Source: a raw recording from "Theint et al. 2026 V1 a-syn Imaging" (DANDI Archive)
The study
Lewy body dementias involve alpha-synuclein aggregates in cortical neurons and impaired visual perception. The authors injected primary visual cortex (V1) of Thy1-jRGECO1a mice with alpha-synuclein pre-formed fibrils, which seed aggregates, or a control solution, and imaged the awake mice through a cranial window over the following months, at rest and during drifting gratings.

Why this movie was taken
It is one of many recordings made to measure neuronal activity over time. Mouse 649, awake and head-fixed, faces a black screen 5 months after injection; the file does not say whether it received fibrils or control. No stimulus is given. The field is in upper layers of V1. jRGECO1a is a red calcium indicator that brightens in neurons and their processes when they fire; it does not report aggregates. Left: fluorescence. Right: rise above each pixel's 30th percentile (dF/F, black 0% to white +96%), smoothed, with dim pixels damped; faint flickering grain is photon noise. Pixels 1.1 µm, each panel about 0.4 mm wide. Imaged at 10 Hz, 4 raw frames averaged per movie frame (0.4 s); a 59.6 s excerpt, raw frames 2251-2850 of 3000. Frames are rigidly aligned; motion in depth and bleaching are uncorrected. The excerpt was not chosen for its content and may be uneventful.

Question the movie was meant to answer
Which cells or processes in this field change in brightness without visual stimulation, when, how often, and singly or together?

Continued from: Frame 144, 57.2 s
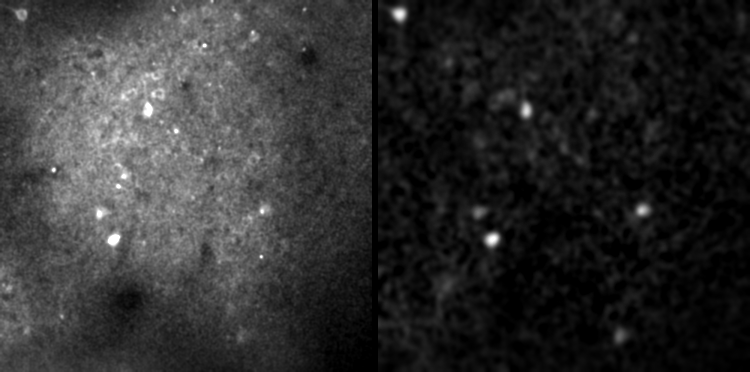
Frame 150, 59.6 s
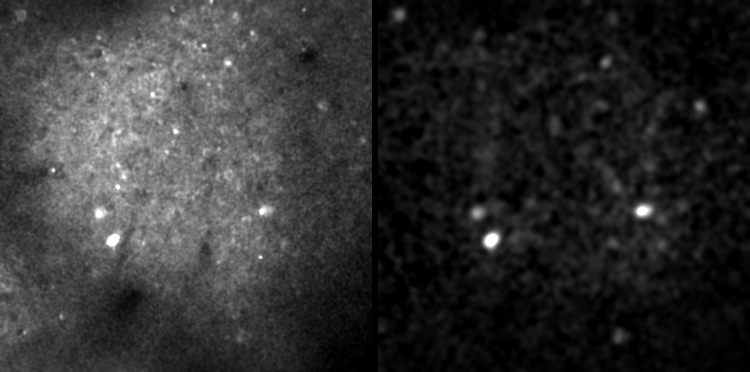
The shared episode continues, carried by the brightest cell and its partner 0.17 mm away. The brightest cell dips to about half the scale at 57.6 and 58.8 s but returns to the top by 58.0 s and again by 59.2 s. The distant cell climbs to near the top by 58.0 s and stays well above baseline throughout, with a shallower dip at 58.8 s. Activity this sustained probably needs repeated bursts in both, perhaps under common drive, since calcium would clear well within a second if spiking stopped. The matching dip at 58.8 s may partly be a focus change.

The neighbour 30 µm away stays near baseline from 57.6 to 58.8 s, apart from a faint rise at 58.0 s, and is moderately active again by 59.6 s, so proximity does not dictate co-firing. The far-corner ring fades after 58.0 s but keeps a modest signal while the two leaders persist. The teardrop cell declines step by step to near baseline by 58.4 s with the ring beside it still in view, favouring calcium clearance as its firing waned over loss of focus. The excerpt ends mid-episode.

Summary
Excitatory cortical neurons admit calcium when they spike, and jRGECO1a brightens until it is cleared. With no stimulus, a small group in this V1 field fired repeatedly against a mostly quiet background. The most active cell rose above 30% dF/F and fell back below 15% sixteen times, near 0.8, 2.4-6.4, 7.6, 11.2, 15-16, 19-22, 22.8, 27-28, 30, 32-33, 34-36, 38-42, 43-44, 47-48, 50.8 and 56-59.6 s. By the same measure its neighbour 30 µm away rose seventeen times and a cell 0.17 mm away eight. Membership and order varied: the pair fired without the distant cell at 7.6, 11.2 and 50.8 s, the neighbour led at 16.8 s, a ring-shaped cell dominated at 38.4 s, and an upper cell fired alone at 45.6 s. Near-silence separated episodes, as at 14.4 and 29 s. Single bursts faded in about a second or less, in keeping with the indicator's half-decay of 0.11-0.18 s in Thy1 mice (PMC6181368), so longer plateaus probably needed continued spiking. Depth shifts, clearest at 5-6 and 34 s, leave some weak or abrupt changes unresolved. The excerpt ends mid-episode.

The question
Partly answered. A minority of cells change without visual stimulation, and the main trio does so both singly and together. The most active cell and its neighbour each rise about every 4 s on average, irregularly; the distant cell about half as often. Activity in the brightest cell correlates with the neighbour (r = 0.63) and the distant cell (r = 0.69), above every circularly shifted control, yet those two correlate only weakly with each other (0.23). Shared episodes are clearest near 5, 20, 34.4, 39.6, 47.2 and 57-59.6 s, but staggered starts and stops argue against one synchronous volley. At 14.4 s the pair's bodies are visible yet silent, so their large later rises are best explained by firing; cell bodies also change little in brightness with shifts of a few microns (PMC7318612). Weak upper-field and neuropil changes are less secure. One minute cannot establish stable rates, spike counts or cause, and the treatment group is unknown.

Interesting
1. A wider constellation recurs: the trio, the far-corner ring and a lower cell are up together near 5, 20, 34, 47 and 57-60 s. The lower cell tracks the corner ring (r = 0.89), and an edge cell about 90 µm from the neighbour tracks it (r = 0.85). This could be a loose ensemble, as described in spontaneous layer 2/3 activity (PMC8376248), or partly the return of one focal depth. Confidence: moderate for the trio, low to moderate for the others. Test: volumetric imaging with a calcium-independent reference fluorophore, over the full recording.

2. The adjacent pair often co-fires but separates within episodes (16.8, 33, 35.6, 57.6-58.8 s), while the distant cell outlasts the brightest in only some episodes (1, 36 and 48 s but not 6 or 41 s). They may share input but differ in local inhibition or excitability. Confidence: moderate for the separation, low for the mechanism. Test: faster imaging with paired recording or single-cell photostimulation.

3. Tissue displacement probably accompanies activity. Fine background texture away from the active cells changes together with the brightest cell (r about 0.8), and steady puncta dim slightly as it rises. In an earlier recording of this mouse and in another mouse, texture did not follow the neuropil in this way. Movement or arousal could drive both, although locomotion alone barely changed excitatory V1 cells in darkness (PMC5030095). Some of the texture may also be active fine processes. Confidence: moderate for the association, low for the cause. Test: pupil and locomotion tracking with axial-motion correction.

